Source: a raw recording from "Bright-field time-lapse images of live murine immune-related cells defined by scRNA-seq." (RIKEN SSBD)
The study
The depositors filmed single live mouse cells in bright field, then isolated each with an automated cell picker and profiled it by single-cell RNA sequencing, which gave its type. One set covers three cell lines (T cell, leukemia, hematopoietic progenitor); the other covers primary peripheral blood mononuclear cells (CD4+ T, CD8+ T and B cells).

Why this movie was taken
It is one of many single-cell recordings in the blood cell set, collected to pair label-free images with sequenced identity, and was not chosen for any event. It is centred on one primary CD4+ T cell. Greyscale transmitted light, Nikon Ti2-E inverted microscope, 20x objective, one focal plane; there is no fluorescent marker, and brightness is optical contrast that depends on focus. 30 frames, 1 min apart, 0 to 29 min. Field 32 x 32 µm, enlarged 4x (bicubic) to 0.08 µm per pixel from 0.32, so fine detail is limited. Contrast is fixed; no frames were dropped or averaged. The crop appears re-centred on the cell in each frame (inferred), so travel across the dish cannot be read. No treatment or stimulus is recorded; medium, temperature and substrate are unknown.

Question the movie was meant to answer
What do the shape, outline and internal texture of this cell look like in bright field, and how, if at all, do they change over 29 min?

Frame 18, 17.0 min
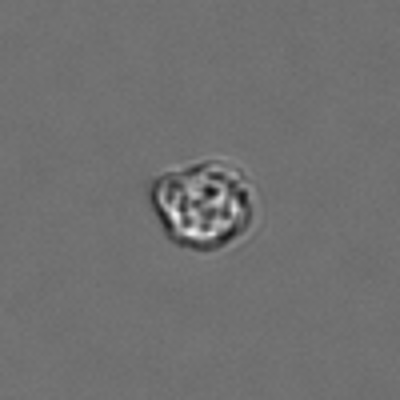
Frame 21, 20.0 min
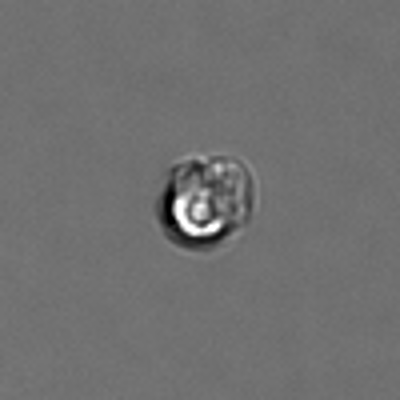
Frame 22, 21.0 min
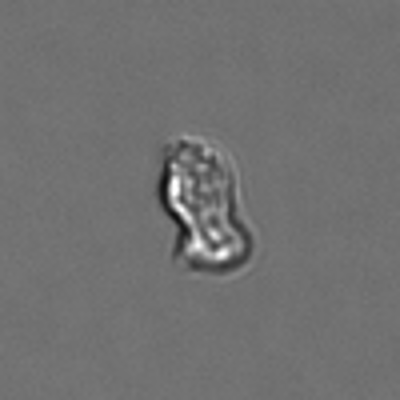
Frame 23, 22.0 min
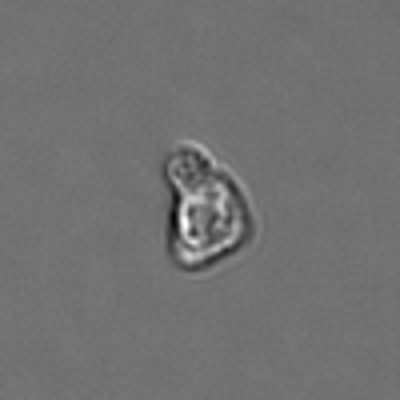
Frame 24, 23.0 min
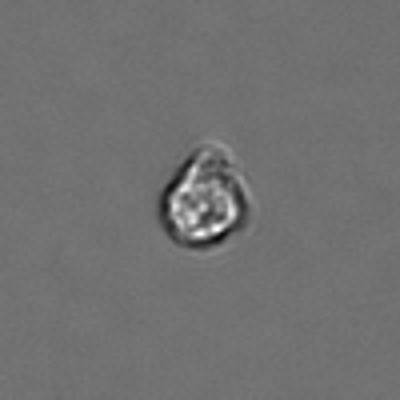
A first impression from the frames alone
The constriction may stay nearly still against the dish while the T cell passes through it. Seen: the waist lies near the leading end at 21 min and near the trailing knob at 22 min. Read from the close-ups, it shifts about 4 µm rearward within the re-centred cell. The notes put the cell's advance past the background over the same minute at about 5 µm in the opposite direction. Inference: the waist itself moved only about 1 µm relative to the dish, within reading error of stationary. Known from other work: crawling lymphocytes can show a constriction that stays put while the body flows through it. Pure drift would carry waist and cell together unless the cell happened to reshape at a matching rate. This is the most specific sign of self-driven movement here, but it rests on one frame pair, and the two waists may not be the same structure.

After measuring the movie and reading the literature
T-cell waist looks still for one minute only
In 1 of 25 usable one-minute steps, the narrow waist of a moving T cell stays at nearly the same place while the cell advances 5 µm, but this is about what chance allows over the movie, the waist then travels with the cell, and a round B cell moves the same way.

A crawling cell can leave a shape feature fixed to the ground while its body moves past. The first reader saw a possible case in a blood CD4+ T cell: a waist near the leading end at 21 min and a neck near the trailing knob at 22 min.

The tests that would decide it, second-scale imaging and dish-fixed landmarks, are not available. Those that could be run mostly go against it.

The geometry holds for 1 of 25 usable steps. The background registers in every frame pair, two-minute registrations agree within one original pixel, and a dot in frames 1-5 gives the same shifts. From frame 22 to 23 the cell advances 5.1 µm; the right notch moves about 0.5 µm and the left 1.6-2.6 µm, depending on which of two left concavities is used. A stuck cell jitters 0.5 µm against the background, so that is the error.

In the next two steps the neck moves 6-8 µm, with the cell. Over the movie 5 of 73 notches reappear at one dish position, against 5% by chance, and 0 of 3 sister T cells exceed chance. A synthetic fixed waist is recovered, so the method can see one.

Some results cut the other way. A two-sided match like this occurs in only 6 of 629 unrelated pairings; searching 25 pairs makes one about 20% likely, with a tolerance chosen afterwards. One of nine late-frame tests reached p=0.04. The notch finder also fires on the round B cell and the stuck CD8 cell, so single hits mean little.

Self-driven movement does not follow from the advance. Five of six filmed cells, on three plates, move the same way in the image, including a round B cell on this plate at 8.4 µm/min. A shared passive cause is likely but untested: debris in one sister movie stays put, which excludes stage drift there but also argues against strong flow at the floor, and step correlation with the B cell is weak.

Could processing have produced it? The re-centred crop makes any fixed structure appear to slide rearward; registration removes that within about 0.5-0.8 µm. Fourfold enlargement adds no detail. One-minute sampling is the serious limit: a step exceeds half a cell length, so two different waists can pose as one. No averaging or frame dropping is recorded.

Best reading: the first narrowing relaxed and a separate rear-knob neck was then visible. Nearest paper opened: Dictyostelium side bumps fixed to the substrate reach the rear in about a minute; only cell type and waist form would be new. No source paper was found.

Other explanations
1. A brief constriction or contact site fixed to the dish, with the cell passing through (about 13%). For: the frame 22-23 geometry and its per-pair rarity of about 0.01; weak late excess in one segmentation. Against: next two steps, no excess overall, 0 of 3 sister cells. Steps exceed half a cell length, so brief fixed waists could be missed.
2. A rearward shape wave on a weakly attached or free cell whose speed happens to match the transport (about 15%). For: published in free amoebae. Against: cannot be followed at 1 min.
3. Registration or segmentation artefact (about 5%). Against: three-band agreement, closure, dot check. For: the notch finder is not specific, firing 82 times on the B cell (partly a second overlapping outline) and 54 times on the stuck CD8 cell, and dish error may be 0.5-0.8 µm.
4. Self-driven crawling as the source of the advance: undecided. Five of six cells, on three plates, move toward +y in the image, including the round B cell on the same plate at 8.4 µm/min, straightness 0.98. This favours a shared passive cause (flow, tilt, convection), but shared-bias crawling is not excluded. Step-by-step correlation with that B cell is only 0.38 in y and -0.03 in x, which does not prove a common carrier.
5. Stage drift: unlikely where tested. Debris in plate6_49 stays within about 3 µm for frames 11-14 while the crop moves 20 µm; on plate 5 the CD8 cell stays while a CD4 cell moves 172 µm. The same still debris also argues against strong flow at the dish floor.

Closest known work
Nearest, opened: PMC3212573. Dictyostelium walking on a surface turns pseudopods into side bumps that stay fixed to the substrate and reach the rear after about 1 min; in suspension the bumps move rearward. Same: a shape feature fixed while the body passes, similar time scale. Different: amoeba, convex bumps not a waist, many cells, followed over time. Left as new if the finding were real: only the cell type and the waist form.
PMC3305346 (opened): side curvature peaks of adherent Dictyostelium are stationary relative to the surface and move back relative to the cell at 10.9 µm/min; on non-adhered cells they travel. It cites neutrophil waves that stop at surfaces. Different organism, and contact was imaged.
PMC9614430 (opened): review of amoeboid motility including shape waves and swimming lymphocytes; theory.
PMC8880896 (search abstract only): lymphocyte floating, sliding and stepping motility by attachment.
Stationary constriction rings in lymphocytes are a recalled lead; I found and opened no source.

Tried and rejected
Long-axis width profile as waist finder: unstable in frame 23. Elongation against step length as a sign of self-propulsion: no correlation in this movie (rho -0.11, p 0.57). In two sisters elongation correlates with the next step (rho 0.51 and 0.41), which is compatible with active motion there. Step correlation with the same-plate B cell: inconclusive. Reading the matches at frames 23-28 (0.5-1.3 µm) as serial fixed waists: most tests are at null, one of nine at p=0.04. Subpixel offsets as proof of a camera-fixed background: not decisive.

